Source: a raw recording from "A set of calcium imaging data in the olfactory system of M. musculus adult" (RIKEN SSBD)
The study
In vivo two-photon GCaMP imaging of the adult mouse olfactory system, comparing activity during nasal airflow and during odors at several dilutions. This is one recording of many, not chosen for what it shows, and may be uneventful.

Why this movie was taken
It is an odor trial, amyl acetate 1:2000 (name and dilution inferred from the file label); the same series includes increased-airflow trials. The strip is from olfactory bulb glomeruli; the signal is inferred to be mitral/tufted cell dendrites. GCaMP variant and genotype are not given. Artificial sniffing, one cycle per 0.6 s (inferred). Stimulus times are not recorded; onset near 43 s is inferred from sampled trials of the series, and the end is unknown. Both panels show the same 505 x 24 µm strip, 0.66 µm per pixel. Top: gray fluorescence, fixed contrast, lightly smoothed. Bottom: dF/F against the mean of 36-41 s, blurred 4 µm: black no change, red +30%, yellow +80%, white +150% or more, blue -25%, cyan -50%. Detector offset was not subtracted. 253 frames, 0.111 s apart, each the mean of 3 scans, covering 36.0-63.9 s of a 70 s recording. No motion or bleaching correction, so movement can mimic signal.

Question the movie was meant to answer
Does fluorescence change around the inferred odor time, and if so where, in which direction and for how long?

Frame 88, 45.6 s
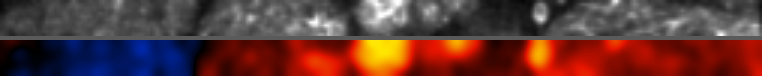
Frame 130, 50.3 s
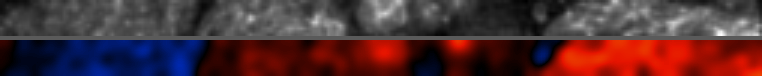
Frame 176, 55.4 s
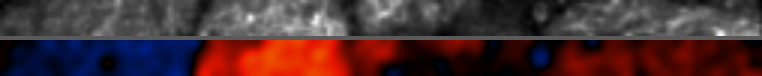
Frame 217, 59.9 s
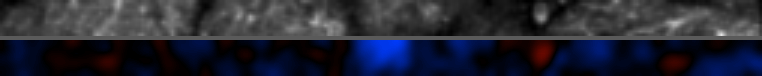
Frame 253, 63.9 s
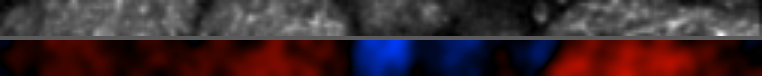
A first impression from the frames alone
After a strong odor response, calcium settles about 15% below baseline and sniff-locked drive stays nearly lost. Seen: this compartment rises to about 80-90%, fades to near 5% by 53 s, crosses baseline near 56.4 s and sinks to about 15% below. It stays there to the end with about a fifth of its pre-odor sniff rhythm. The low zone has the same outline as the earlier response and stops at the glomerular borders, while neighbours regain normal rhythm. The second glomerulus peaked just as high but has no lasting dip, so peak size alone does not predict the after-effect. Response duration may matter more. Inference: adaptation of the sensory neurons for this receptor, or lingering presynaptic inhibition, removes the airflow-driven input as well as the odor input. That would leave a glomerulus-specific trace of the recent odor in the no-odor rhythm. Slow local bleaching or focus drift is not excluded.

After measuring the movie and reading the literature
Glomerulus goes dim and quiet after odor
In one recording, after a strong odor response, one small smell-processing unit in a mouse's brain fell below its starting brightness and largely stopped following the breathing rhythm for at least 7 seconds; a weaker drop followed stronger airflow with no odor named, so the effect may not be special to odor.

What could not be tested comes first. There is one odor trial and one airflow trial of one field, no blank, nothing after 64 s and no sensory-terminal imaging. Cause and repeatability are therefore open.

Glomeruli in this field are never silent: each artificial sniff drives a small calcium wave without odor. After amyl acetate one compartment, the left part of the third glomerulus, loses most of that drive. By a criterion set afterwards (level at least 15% down, rhythm at 0.65 or less) it is 1 of 8 compartments.

The observation holds. The compartment peaks at +134% in gray, decays to +12% by 53-55.5 s, crosses baseline at 56.6 s and is flat near -31% after 60 s. The color panel halves this because it keeps detector offset. The rhythm falls from 11.2% to 2.2%, above a 0.5-1.3% floor; a phase-free measure gives 0.22, and every part of the compartment shows it. The three large neighbours keep 92-119% of their rhythm, but two small ones keep about half, so the border is not clean. Bleaching, drift and processing do not explain it: averaging and smoothing treat all compartments alike. Focus was not tracked, and contrast in the patch falls more than its mean.

The companion trial, labelled increased airflow, also ends with dips: -18% with rhythm 0.61 in the same compartment, and -22% with 0.39 in the second glomerulus, which had no dip after odor. That is 2 of 8, with some compartments drifting down together. So the after-effect does not look special to odor. Response size or duration does not predict it after odor: the rightmost glomerulus responds as long, at a similar mean, and recovers at once.

When the first glomerulus is suppressed by odor, or the last by airflow, level and rhythm also drop together. I infer that the dip is a loss of tonic, airflow-driven activity. Adaptation of sensory neurons fits the steep decay and the nearest opened paper, PMC4585128, but a 7.5-9% rhythm survives until the odor ends. Lingering inhibition fits about as well. Chance fluctuation is not excluded.

Published work covers habituated odor responses, rare off-suppression in 2 of 500 measurements and airflow-dependent resting activity. What remains new is the loss of the no-odor sniff rhythm after stimulation, which I did not find in the passages read. The likely source paper could not be opened and may show it. I rate this a real signal in one trial, and a modest new case of a known kind.

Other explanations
The percentages are separate rough judgements. Rivals 1-3 are possible causes of the loss of drive and can co-occur.
1. Peripheral adaptation (about 35% as main cause). For: compartment specificity, steep decay, PMC4585128. Against: rhythm kept until offset; slow 56-60 s onset.
2. Lingering lateral or presynaptic inhibition (about 30%). For: same signature as stimulus-suppressed glomeruli; a soma-like bright body brightens from about 56 to 60 s. Against: it is back at or below baseline after 60 s while the dip persists, and it adjoins G5, not G3L.
3. Intrinsic after-hyperpolarisation or calcium extrusion (about 15%). Against: G2 and G5 carry load without a dip after odor.
4. Bleaching (about 3% as sole cause for the odor dip). Against: baseline slopes +0.5 and -0.13 %/s; fractional rhythm would be kept; G5 responded 12 s without loss; flat after 60 s. In the airflow trial G1's late downward drift (-7.5% to -12%) leaves a bleaching share open.
5. Focus drift or movement (about 5%). Against: shift <=0.23 um, r=0.975, whole ROI affected alike. For: fine contrast in the ROI falls more than its mean (slope 0.56), which defocus could also give. Depth was not tracked.
6. Chance slow fluctuation of this glomerulus (about 12%). Against: pre-stimulus means stay within about 3%. For: only 7 s of baseline and one odor trial.
General airflow failure is excluded: G1, G2, G5 keep 0.92-1.19 of their rhythm.

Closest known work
Nearest opened: PMC4585128: mitral/tufted GCaMP2 glomeruli after 30 s odor; later responses fall to 70% at 1 min, recover by 6 min, attributed to peripheral adaptation. Same: a glomerular after-effect of odor. What is left as new: a drop of the resting level and of the no-odor sniff rhythm, seconds after odor, in one compartment.
Only passages around search words were read in each paper.
- PMC8474650 (opened): mitral/tufted glomeruli; most return to baseline; 2/500 measurements show an off increase then suppression. Same: post-odor suppression exists. Differs: no sniff-rhythm measure found.
- PMC13116878 (opened): basal glomerular activity partly airflow-driven. Same: a resting level that can be lost. Differs: no seconds-long after-effect found.
- PMC3578271 (opened): OFF and INHIBITED juxtaglomerular cells and odor-inhibited neuropil; a fall below baseline there meant loss of ongoing firing. Differs: during odor, often fast return.
- PMC3610170 (opened): sniff-based prediction with habituating amplitude; no post-odor loss found.
- PMC7378796 (opened): sniff-locked GCaMP in sensory and projection neurons.
- PMC8127944, PMC7335155 (opened): nothing matching. PMC4219419, PMC11908152 (opened): words not found.
- PMC4463813 (not opened; abstract): mitral-cell after-hyperpolarisation.

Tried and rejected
- Duration or total response as predictor: not supported in the odor trial. G5 averages +47 to +50% for 12 s against +55% in G3L and has no lasting dip; block correlation -0.12.
- Odor-specific trace: not supported; 2 of 8 compartments dip after airflow, though whether that trial was odor-free rests on its label.
- Frequency or phase shift faking rhythm loss: rejected, band RMS 0.22 and high-pass 0.28.
- Processing: the movie averages 3 scans (9 Hz, enough for 1.67 Hz), smooths, and clips 36-64 s of 70 s. Averaging and smoothing act equally on all compartments and all times, so cannot silence one late. The dF/F color and retained offset change the size of the dip, not its presence (gray shows it too). The excerpt hides recovery after 64 s.
- Bleaching, drift, duplicates, saturation: tested, insufficient for the odor dip; defocus confined to the patch not tracked.
- General loss of airflow: rejected.
- Permanence: both trials begin with a normal G3L rhythm (11.2%, 12.0%) and end with a dip. If from one session, whichever came first recovered; order and interval are unknown.

